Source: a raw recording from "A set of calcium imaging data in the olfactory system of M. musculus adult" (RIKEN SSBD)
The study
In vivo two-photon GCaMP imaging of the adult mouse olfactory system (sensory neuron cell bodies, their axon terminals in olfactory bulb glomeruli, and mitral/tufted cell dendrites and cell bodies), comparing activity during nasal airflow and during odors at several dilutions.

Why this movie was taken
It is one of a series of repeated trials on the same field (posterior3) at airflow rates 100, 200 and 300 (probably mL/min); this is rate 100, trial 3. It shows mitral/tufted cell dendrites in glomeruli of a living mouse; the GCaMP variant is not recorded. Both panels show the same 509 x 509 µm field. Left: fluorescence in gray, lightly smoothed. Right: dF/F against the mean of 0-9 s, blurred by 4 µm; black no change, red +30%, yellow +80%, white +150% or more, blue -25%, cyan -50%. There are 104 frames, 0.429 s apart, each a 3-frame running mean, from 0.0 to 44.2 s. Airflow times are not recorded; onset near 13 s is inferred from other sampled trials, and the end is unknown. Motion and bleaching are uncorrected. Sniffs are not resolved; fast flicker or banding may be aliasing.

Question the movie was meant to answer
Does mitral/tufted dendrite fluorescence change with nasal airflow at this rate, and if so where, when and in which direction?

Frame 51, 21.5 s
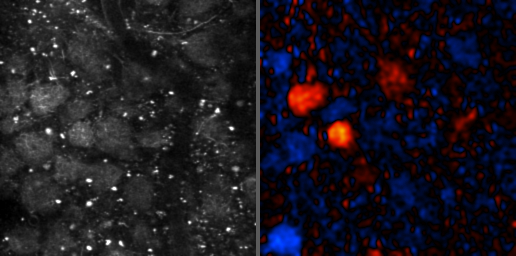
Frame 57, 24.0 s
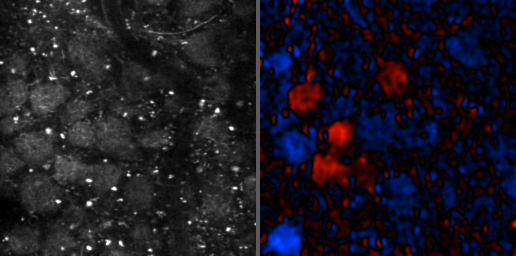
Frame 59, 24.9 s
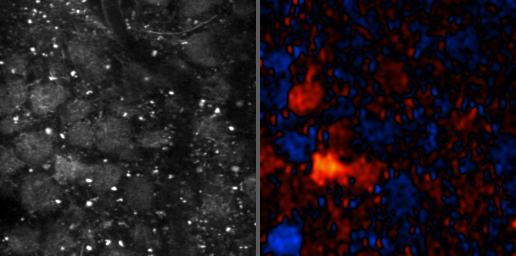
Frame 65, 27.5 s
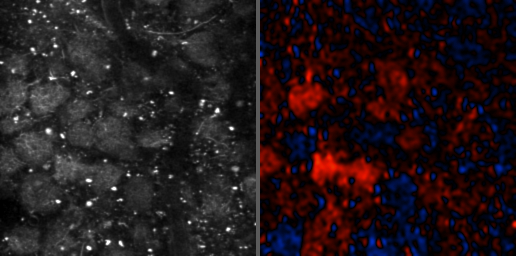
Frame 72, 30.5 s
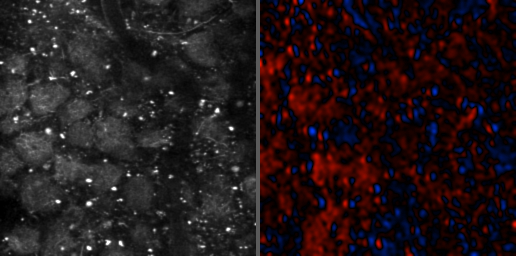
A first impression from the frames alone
An off-type burst in a glomerulus with only a brief weak onset response. Seen: its tufts fill from 23.6 s, reach about 40-50% above mean at 24.9-25.3 s and decline over about 5 s, just as the small round glomerulus collapses. According to the notes, the same timing recurs in all other trials checked at three flow rates. Inference: the end of airflow, near 23.4 s, probably triggers it through receptor neurons sensitive to falling pressure, release from local inhibition, or a changed sniff. The background does not mention responses to the end of airflow. This tuft shows no deep dip beforehand that would make simple rebound from suppression obvious.

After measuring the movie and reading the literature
A glomerulus that lights up as airflow ends
In one mouse's smell centre, one small cluster of nerve-cell branches barely reacts when air starts to move through the nose but lights up strongly about ten seconds later, probably when the air stops, in all six recordings checked at three flow rates.

What could not be tested comes first: no movie varies flow duration and no valve, breathing or receptor-axon record exists. That the event marks the end of airflow is an inference, and its mechanism is open.

Glomeruli are the knots where nose cells hand signals to mitral and tufted cells. Moving air alone activates many of them (summarised in PMC13116878). The first reader noticed one that brightened late.

The event is real. The left half of an elongated structure stays near baseline until about 23 s, reaches 64% at 25.3 s and decays over about 5 s. Stimulus-free windows change by at most 8.6% in any movie, against 45-67% at the event. Drift is slow and below one pixel, bright puncta do not step, and the adjacent round glomerulus falls while this one rises. The three-frame averaging blurs timing slightly but cannot create it.

It recurs in six of six trials, at 23.9-24.2 s half-rise, 10.0-10.4 s after flow onset, at three flow rates. Of 24 boxed glomerular regions, three show a reliable late rise in all six trials, and this is the largest. At rates 200 and 300 the strongly flow-driven glomeruli fall at the same time in three of three movies. At rate 100 that alignment is poor: in two of three movies the round glomerulus falls fastest earlier. A broad 14-17% rise of the surroundings adds to the signal at rate 100, but 55-70% remains after subtracting the ring.

Two details refine the first reading. The weak onset response is probably mostly diffuse light: onset brightening runs as an even gradient across the target, while the late event is sharply confined to it. And late size does not grow with flow rate; the trend is slightly negative (rho -0.74, p 0.09, n = 6), although the round neighbour is about three times more active just before offset at 200/300. This counts against release from inhibition in proportion to that neighbour, and also against a graded sensor of falling pressure. Residual odor, a valve transient or changed breathing remain possible. Circuit OFF excitation is a leading guess, about 0.45.

The kind is known. PMC3578271 found OFF cells (3%) and OFF glomerular regions (2%) for odors and showed with three durations that they follow offset. What may be new is an OFF response with airflow and no added odor, in M/T dendrites. The likely source, Iwata et al. 2017, could not be opened and may show it.

Decisive tests: vary flow duration, ramp flow down, image receptor axons in the same glomerulus, and record breathing and valve state.

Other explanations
1. Receptor neurons sensitive to falling flow or pressure (about 0.2). For: nearly pure OFF, no dip. Against: OFF does not grow with rate (rho -0.74, n = 6). Peaks at onset are also rate-independent (314-331% in the round glomerulus), but its sustained level does scale with rate, so general saturation is not a sufficient excuse. Not tested: axon imaging.
2. Odor, humidity or valve transient as the line closes (about 0.17). For: rate-independent, stereotyped, confined to few glomeruli. Nothing direct against; not testable here.
3. Changed breathing at flow end (about 0.1). No respiration trace; 0.3 s timing spread across trials makes it less likely.
4. Long-latency response to onset (about 0.05). Duration never varies, so not excluded; the co-timed fall at 200/300 argues against it, but at rate 100 that support is lacking in 2 of 3 movies.
5. Artefact of motion, focus, display or averaging (under 0.02). The 3-frame mean blurs timing by about one frame either side but cannot make a 45-67% local change. Single-plane imaging may miss or mix tufts in depth.
6. Spontaneous burst (under 0.01): 6 of 6 at one time, never above 10% elsewhere.
7. Diffuse neuropil rise: at rate 100 surroundings also rise 14-17% (1-4% at 200/300). It contributes, but 55-70% remains after ring subtraction.

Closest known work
PMC3578271 (opened) is the nearest. Two-photon calcium imaging in mouse olfactory bulb found OFF responses at odor offset, verified with three stimulus durations; 3% of responding cells and 2% of 91 responding glomerular regions were OFF; 4 of 7 inhibited cells rebounded. Same: a rare glomerular OFF calcium rise. Left as new: airflow without added odor, M/T dendrites, three flow rates. It has the duration test that this dataset lacks.
PMC6397952 (opened): M/T cells selective for odor-concentration increments or decrements, likened to ON/OFF. Differs: odor at constant airflow, spikes.
PMC3027679 (opened): nasal flow rate reshapes rat bulb activity, some M/T cells follow respiration when airflow is applied; no OFF glomerulus in the passages read.
PMC13116878 (opened): airflow contributes to basal glomerular activity; no flow-offset response in the passages read.
PMC8059884 (opened): diverse glutamate drive onto M/T tufts, including prolonged post-odor responses; no airflow OFF in the passages read.
PMC11908152 (opened): odor-evoked suppression in M/T glomeruli; no OFF in the passages read.

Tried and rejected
Motion or focus jump near 24 s: rejected. Spontaneous event: rejected. Spill-over from the round glomerulus: rejected, it falls while the target rises. Real weak ON response: doubtful, since the onset profile has no peak at the target. Growth with flow rate: not seen, trend is negative and not significant at n = 6. Rebound from a deep dip: not seen in the target, though the left-edge OFF region dips. OFF as a general property of the field: rejected, 3 of 24 boxed regions in 6 of 6 trials; several others rise only at rate 100 or fall. Duration dependence, valve time, breathing and axon input: not testable here.

